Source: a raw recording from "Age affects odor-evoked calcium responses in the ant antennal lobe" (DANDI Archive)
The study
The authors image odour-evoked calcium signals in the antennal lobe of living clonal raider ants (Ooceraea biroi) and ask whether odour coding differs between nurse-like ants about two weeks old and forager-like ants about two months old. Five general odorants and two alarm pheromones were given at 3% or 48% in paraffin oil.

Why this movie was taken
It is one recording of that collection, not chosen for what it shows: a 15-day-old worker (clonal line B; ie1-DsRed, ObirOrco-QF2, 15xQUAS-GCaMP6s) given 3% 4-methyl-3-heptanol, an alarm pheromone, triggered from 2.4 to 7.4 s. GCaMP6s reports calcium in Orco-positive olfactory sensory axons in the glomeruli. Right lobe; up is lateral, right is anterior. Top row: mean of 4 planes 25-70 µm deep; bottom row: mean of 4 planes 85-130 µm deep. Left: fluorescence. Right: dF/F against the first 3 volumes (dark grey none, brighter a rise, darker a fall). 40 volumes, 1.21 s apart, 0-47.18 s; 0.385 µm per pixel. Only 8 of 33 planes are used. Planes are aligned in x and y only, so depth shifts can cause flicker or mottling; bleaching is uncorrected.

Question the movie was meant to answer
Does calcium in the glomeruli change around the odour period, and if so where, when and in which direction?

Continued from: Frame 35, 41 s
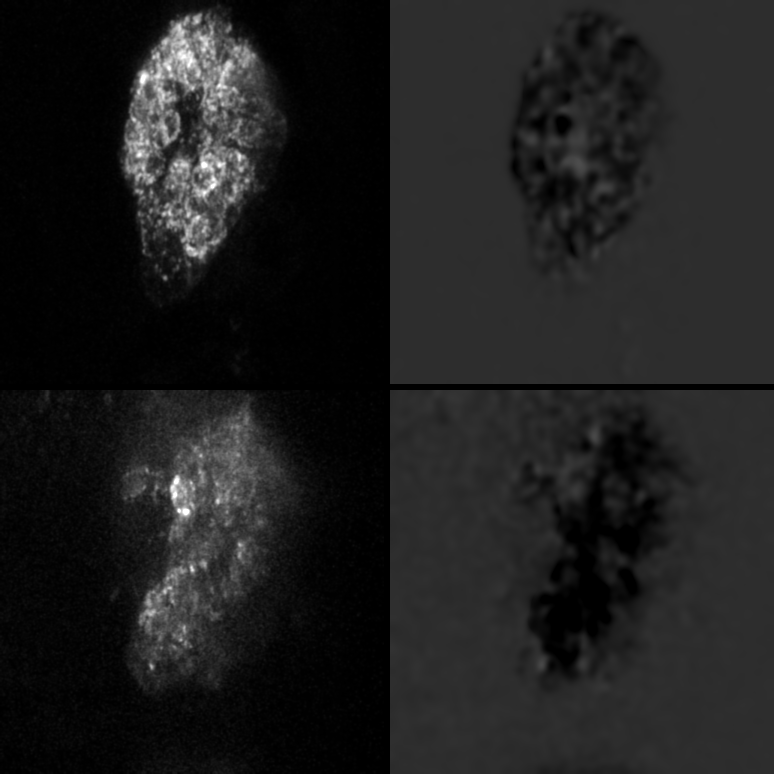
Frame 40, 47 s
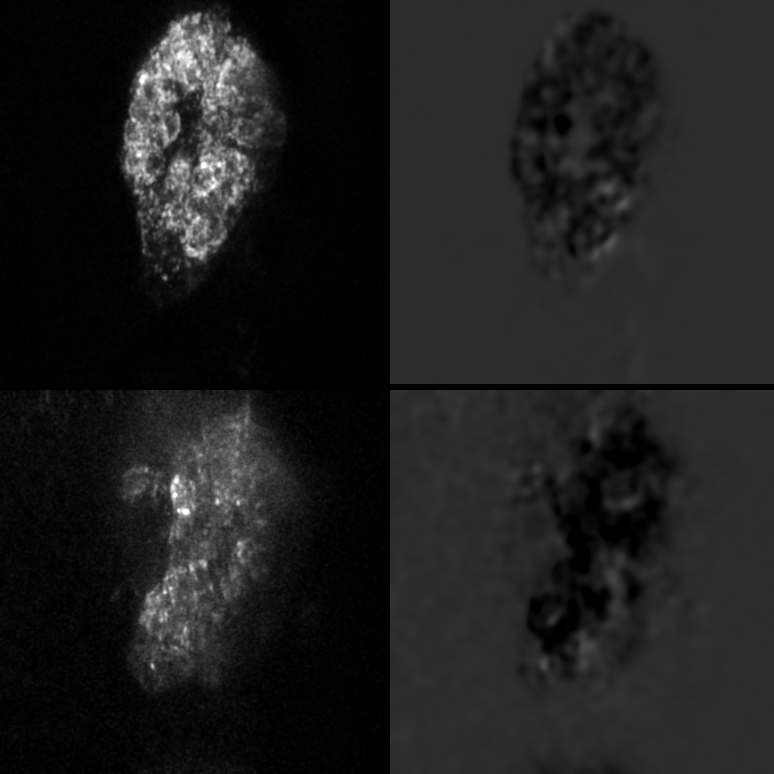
The terminals of the deep medial patch end the recording at resting calcium, about 40 s after the trigger ended. Broad deep darkening holds through 44 s; at 45 s the strip beside the patch and the anterior band return, vanish at 46 s and partly reappear at 47 s, while the rounded patch itself stays within about 5% of baseline. GCaMP6s should not load and clear that fast, and the shallow anteromedial rim lightens at 45 and 47 s too, so both depths are probably shifting together. The bright arc within the deep lateral neuropil at 47 s could be a glomerular rim moving into the sampled depth.

The patch's whole course, a rise from about 8 s, a plateau near 20% and a return to baseline by about 30 s, therefore still fits one glomerulus responding slowly, with movement blurring its size and decay. The lateral streak has faded nearly to baseline, from a peak during the odour, and remains a weaker candidate. The lasting darkening fits bleaching plus displacement better than inhibition. Other responding glomeruli could lie in unsampled planes or be hidden by this motion.

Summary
In this clonal raider ant, Orco-positive receptor axons bring odour signals from the antenna to antennal lobe glomeruli, where spikes should raise presynaptic calcium and drive transmitter release. GCaMP6s reports that calcium, not the lobe's output.

Before 4-methyl-3-heptanol, the terminals sat at resting calcium. During the 2.4-7.4 s trigger, a strip and a posterior streak on the deep margins came and went with movement, while a lateral streak rose to over 35% at 6 s and then faded slowly. From about 8 s, a compact patch at the deep lobe's medial end, about 9 µm across and probably one glomerulus, rose to a plateau near 20% (12-21 s), fell to about 10% at 22-28 s and was at baseline by 31 s. A neighbouring strip and band flickered at 21, 23, 27-28, 36 and 45-47 s, some swings too fast for GCaMP6s clearance, as the tissue moved in depth. Darkening spread across deep glomeruli, strongest from 41 s, fitting displacement plus bleaching better than inhibition.

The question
Yes, probably: calcium rises in one glomerulus at the medial end of the deep lobe, starting near 8 s, around trigger end, and lasting to about 28 s. Two things favour calcium over drift. The shallow lobe returned close to its starting depth at 16-19 s, when the patch was raised, and again at 33-35 s, when it was near zero. And in a second recording of this ant with the same odour, terminals at the same place rose from 7-8 s with a similar size and decay; another ant's deep glomeruli also responded from about 8 s, so the delay probably reflects delivery. Movement still moves the patch by up to about 10%, so its size is approximate. The lateral streak is a weaker candidate, since it is not repeated in the second recording, where movement obscures that area. The shallow glomeruli show no convincing rise. Falls are visible, at 5 s and especially at 33 and 41-47 s, but they cross glomeruli and are not good evidence of inhibition. With 8 of 33 planes shown, other responses could be missed.

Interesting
1. The deep medial terminals brighten late and stay bright for some 20 s. Lingering pheromone or prolonged receptor firing could sustain them, which might prolong an alarm signal. Confidence in the rise is moderate, in its alarm role low: 3-hexanone also raised this spot in the same ant, from about 6 s, so the glomerulus may be broadly tuned or sense the stimulus airflow. Paraffin-oil blanks, 48% odour, depth-corrected full volumes and a measured odour time course would test this.

2. Several shallow glomeruli look ring-like whenever the tissue sits at its second depth (about 2-15, 21-31 and 36-47 s), suggesting that receptor axons end mainly in the rim and leave a core for other neurons' processes. Confidence is moderate, since the rings come and go with depth. High-resolution stacks with synaptic and projection-neuron labels would test it.

3. A few spots on the deep posterior margin stay very bright throughout. They could be dense axon bundles, strongly expressing terminals or terminals with high resting calcium. I am sure of the brightness, not its cause. Axon tracing, anti-GCaMP staining and a calcium-insensitive membrane reporter could separate these.

